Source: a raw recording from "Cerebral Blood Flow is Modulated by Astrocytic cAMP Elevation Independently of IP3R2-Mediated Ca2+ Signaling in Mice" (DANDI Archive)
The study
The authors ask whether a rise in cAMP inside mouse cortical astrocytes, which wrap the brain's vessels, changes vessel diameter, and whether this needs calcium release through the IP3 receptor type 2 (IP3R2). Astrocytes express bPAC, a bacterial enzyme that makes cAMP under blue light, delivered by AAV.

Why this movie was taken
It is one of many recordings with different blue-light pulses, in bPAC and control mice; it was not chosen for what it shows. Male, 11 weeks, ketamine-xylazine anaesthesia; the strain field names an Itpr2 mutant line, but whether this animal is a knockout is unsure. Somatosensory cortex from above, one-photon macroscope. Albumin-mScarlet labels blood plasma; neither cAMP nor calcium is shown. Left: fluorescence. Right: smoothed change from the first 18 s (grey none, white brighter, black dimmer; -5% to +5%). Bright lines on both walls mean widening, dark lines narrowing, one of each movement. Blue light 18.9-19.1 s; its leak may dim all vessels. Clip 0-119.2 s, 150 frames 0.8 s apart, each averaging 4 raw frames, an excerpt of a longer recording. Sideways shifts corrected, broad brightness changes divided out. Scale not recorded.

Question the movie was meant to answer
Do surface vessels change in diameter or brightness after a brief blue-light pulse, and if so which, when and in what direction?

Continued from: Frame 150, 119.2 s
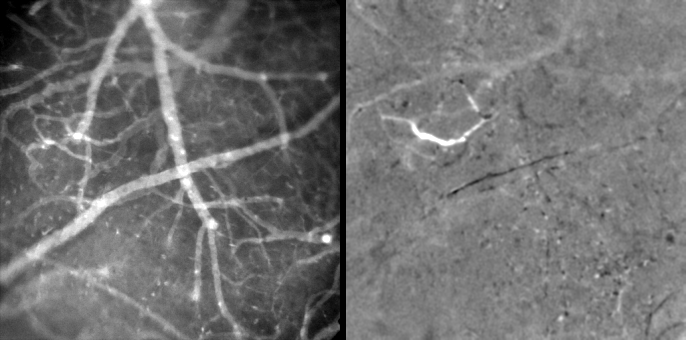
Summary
Smooth muscle sets pial artery diameter, and astrocytes, unseen here, could influence it if blue light raises their cAMP. Albumin-mScarlet reports plasma, so paired wall lines suggest diameter change, while whole-lumen changes more likely report the plasma-to-red-cell ratio. Small vessels, probably venules, already exchanged plasma-rich and red-cell-rich blood before the light, with sharp swings at 14.4-18.4 s, and continued to 119.2 s. The oblique vessel, probably an artery, fluctuated by only about 1% before the light, and the faint streaks at 18.4-19.2 s lie within that range. It narrowed marginally near 27 s, widened from about 29 s to a plateau of about 3% at 32-35 s (5-7%, locally more, in the widest stretches), and was back at baseline by about 38-42 s. From about 46 s it narrowed along most of its length, by about 4.5% at 57 s and 6% at 86-87 s, easing in between, and was still about 2% narrow at 119.2 s. Both walls moved inward together. The main trunks stayed within about 2%.

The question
Yes for diameter, but the cause is only partly answered. The oblique vessel widens by about 3% from 10 to 18 s after light (about 29-37 s), then narrows from about 46 s to the end, most at 86-87 s. Both phases exceed its resting fluctuation, and matching movement of the two walls argues against a sideways shift. Small vessels brighten and dim in both directions, but they did so before light, so this is not a light response. In the same mouse under a 3 s pulse, this vessel widened far more, by about 11%, peaking nearly 30 s after light onset, while the trunk did not widen; large vessels in one control mouse stayed within 1%, and small ones in another drifted by up to about 3% with no early widening. This makes a light-driven effect on the early widening plausible. One of two other bPAC mice given 200 ms widened by 2-3% near 30 s and then narrowed; the other narrowed and later oscillated. With one trial per mouse, and controls whose vessels may be veins, the later narrowing could be rebound, vasomotion or drifting tone. With genotype uncertain, IP3R2's role cannot be tested.

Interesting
1. The winding vessel and its neighbour change oppositely almost throughout, and packets advance toward their junction. Red cells probably split unevenly upstream, as they do at diverging bifurcations elsewhere (PMC5114676), and drain as separate streams. I am confident of the alternation, less so of the cause. Labelling red cells together with plasma, imaged faster, would test it.

2. The oblique vessel narrows along most of its length, but most, by about 5-10%, beside its crossing with the trunk, where it also hardly widened. Wall tone may be locally regulated, or the overlapping trunk may distort the apparent edges. My confidence is high for the whole-vessel change and moderate for the local excess. Two-photon diameter measurements along the vessel, with smooth-muscle calcium imaging, would separate these; an arterial marker would settle its identity.

3. A fine vessel between the trunks builds up nearly fixed bright and dark stretches from about 30 s, creeping slowly, until the dark clump shrinks abruptly at 75.2-76.8 s. Red cells, or perhaps a white cell, may partly block it. My confidence is moderate for slow flow, low for the cause. Line scans with leukocyte and platelet labels would test this.

